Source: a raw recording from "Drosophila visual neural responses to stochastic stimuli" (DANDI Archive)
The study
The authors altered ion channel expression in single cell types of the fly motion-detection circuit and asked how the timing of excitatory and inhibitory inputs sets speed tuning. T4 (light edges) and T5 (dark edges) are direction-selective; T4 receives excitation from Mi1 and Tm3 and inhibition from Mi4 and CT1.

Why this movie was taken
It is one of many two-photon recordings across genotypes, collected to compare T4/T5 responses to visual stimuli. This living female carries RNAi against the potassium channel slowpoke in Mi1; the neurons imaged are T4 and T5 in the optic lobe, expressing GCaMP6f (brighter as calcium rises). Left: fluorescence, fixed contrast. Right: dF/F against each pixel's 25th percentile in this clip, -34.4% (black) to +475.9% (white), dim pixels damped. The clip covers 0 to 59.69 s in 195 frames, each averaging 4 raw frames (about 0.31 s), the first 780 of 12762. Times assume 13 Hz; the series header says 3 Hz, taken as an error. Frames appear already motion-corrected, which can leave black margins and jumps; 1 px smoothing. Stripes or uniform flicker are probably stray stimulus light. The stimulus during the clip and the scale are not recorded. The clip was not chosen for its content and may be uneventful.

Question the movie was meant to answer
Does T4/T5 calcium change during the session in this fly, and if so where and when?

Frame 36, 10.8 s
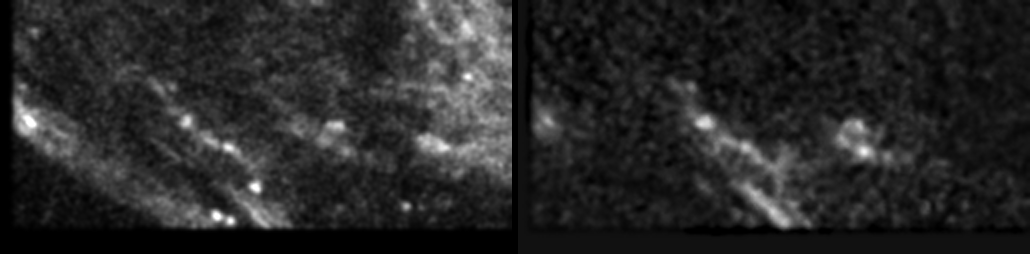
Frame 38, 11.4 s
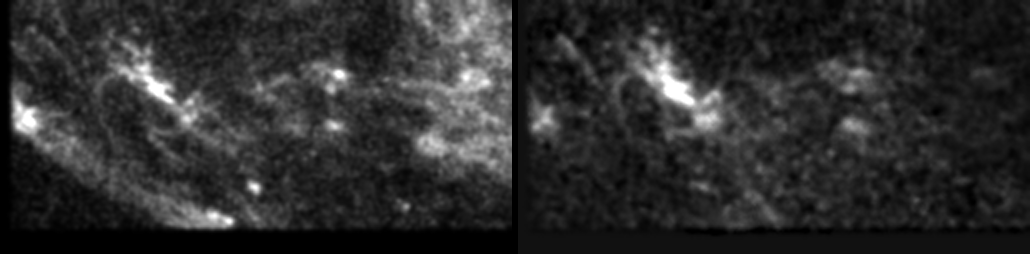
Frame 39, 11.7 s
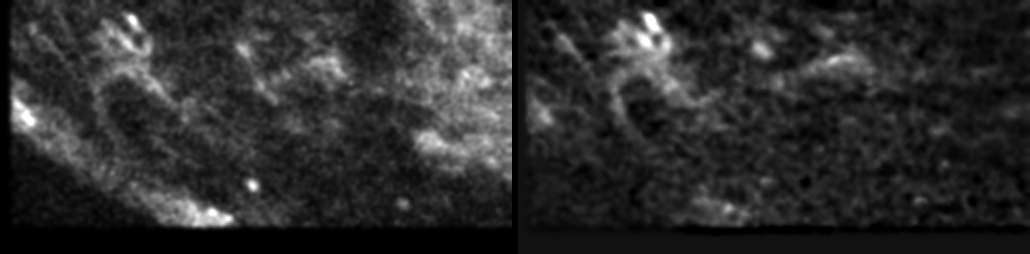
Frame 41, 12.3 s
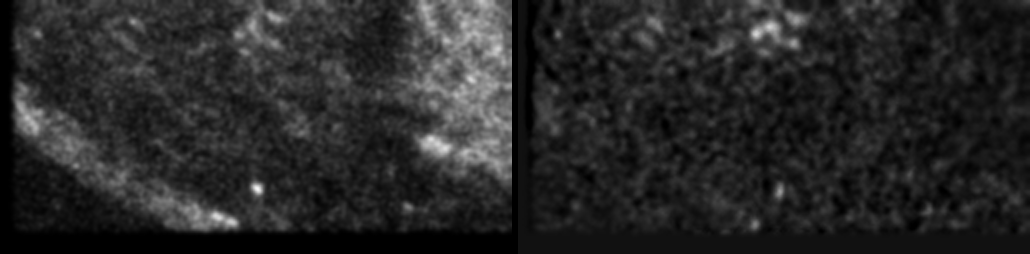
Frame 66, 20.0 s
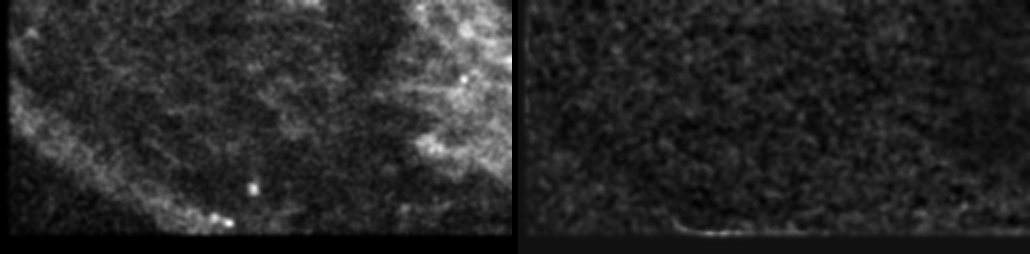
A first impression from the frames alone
The band may carry its activity in the opposite order to the terminals, as a crossed map would. In the upward light-edge sweeps the band's upper end is active first (10.8 s, 58.8 s) and its lower end brightens later (11.7 s, 59.4-59.7 s), while the terminals go from low to high. In the downward light sweep the lower end is bright at 35.1 s and has mostly dimmed by 35.7 s, but the upper patch persists. The lower end rises in all three light sweeps, and at 11.7 s the rise is a diffuse patch, not the straight margin line, so the notes may have been too quick to discount it. It is established that axons between the medulla and the lobula complex pass through the inner optic chiasm, which reverses one map axis. My inference is that the band (medulla layer 10) and the terminals show this reversal in one plane. The middle of the band shows no clear signal, which weakens the case.

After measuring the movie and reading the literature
Fly motion-cell input band partly runs backwards
In one fly, the two ends of a band that probably holds the inputs of motion-detecting cells lit up in the opposite image order to those cells' endings in 2 of 3 bright-edge sweeps but not in the third, so a reversed map is not established, and published anatomy says the fibres blamed for a reversal do not cross.

The test that mattered came out against the claim. A crossed map needs the band's lower end to start first when the light edge sweeps down. In the one downward sweep it did not: it started 0.5 frame after the upper end at half-rise (95% 0.2 to 0.7). The same measure does detect the terminals reversing between directions. Tests on raw 13 Hz data, more trials and a field centred on the band could not be run.

What is real: in this fly both ends of the band brighten in 3 of 3 light sweeps and in 0 of 2 dark sweeps, while a nearby fibre answers only dark edges. The lower-end rise is not the moving margin. Light-only responses fit T4 dendrites in medulla layer 10; that identity is inferred.

In 2 of 2 upward sweeps the upper end leads by 3.3 to 3.6 frames, about 1.1 s, opposite to the terminals. So by onset the upper end leads in 3 of 3 sweeps, whatever the direction. Cancelling delay by subtracting opposite sweeps does give a reversed sign (upper band like low terminals, lower band like higher ones), but it rests on the late fading of the upper patch. That patch lasts twice as long as the lower one and needs two terminal rows to fit it. Inside it the order is inconsistent: flat in one sweep, against reversal in another, and for reversal only by centroid in the third. Five of 12 band steps are silent.

The proposed cause conflicts with anatomy. EM shows that medulla-to-lobula axons cross but medulla-to-lobula-plate axons, T4 included, do not (PMC6797552). Fibres here look compatible with uncrossed wiring, by eye only; yet a simple uncrossed fold would give the upper band higher terminals than the lower end, and the delay-cancelled match is the reverse. My account, an oblique cut through neuropils at an angle plus a broad upper patch, is therefore untested too. A pooled signal with no map order is a serious rival, and several edges or panels are not excluded.

Of five other movies none shows the reversed order. In one, the corner runs the same way as the terminals, with fibres mixed in; in one only the band tip responds; three give no usable band signal. Frame averaging cannot make the upward lead; the single optical section could make the apparent order. The source paper could not be opened. Nothing wider than two patches in one fly is claimed.

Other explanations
1. True reversal through the inner chiasm (first reader). For: 2 of 2 up sweeps; delay-cancelled sign; L2 centroid slope. Against: 0 of 1 down sweep by onset; L3 slope inside the patch; other2 corner runs the other way; EM: T4 axons uncrossed. About 5%.
2. Pooled or out-of-focus signal from many T4 fibres or dendrites at the upper patch: it starts first and ends last whatever the direction, so it has no map order. For: leads at onset in 3 of 3 light sweeps, double width, two components. Against: delay-cancelled values graded over bins 0-3. About 30%.
3. More than one edge or screen panel, so the upper patch saw another edge. For: the stray-light ramp outlasts the field's response and has steps; silent middle. Against: terminals show one sweep each time. About 15%.
4. Moving margin or registration: excluded for the lower rise.
5. Stray light: excluded for the main peaks, which are brief and local while the ramp is slow and lasting; it may feed the weak mid-band rise.

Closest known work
NEAREST, opened: PMC6797552, EM of the second optic chiasm. Same: map between medulla and lobula complex, T4 included. Differs: anatomy, not activity; T4-type medulla-lobula plate axons do not decussate, contradicting the proposed cause. Left as new: only a calcium time order of two band patches in one fly, inconsistent between directions.
PMC5047565, opened: two-photon imaging of T4/T5 terminals in the lobula plate; passages read compare no medulla order.
PMC12488493, opened: EM map of T4 dendrites in layer 10; passages read give no activity order against terminals.
PMC12724164 and PMC5582866: not opened, abstracts only.

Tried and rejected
Margin artefact. Stray light. Delay cancellation: linear on terminals (r=0.99), but opposite sweeps may drive different T4 subtypes and the upper patch is too broad for one position. First onset bootstrap for L3 was uninformative (-3.9 to 3.7) because noise before the event crossed the threshold; replaced by a rise traced back from the peak. Mid-band bins 4-8: noise.
Could processing make it? Averaging 4 raw frames (0.31 s) cannot make a 3.3-3.6 frame lead, but the 0.2-0.5 frame down-sweep lag is at or below one frame and should be read as 'no lower-end lead'. The 25th-percentile dF/F panel was not used for these measurements. A single optical section could produce the apparent order and the silent middle. The excerpt holds 1 down sweep and cuts L3. Not runnable here: raw 13 Hz, the rest of the session, a field centred on the band.

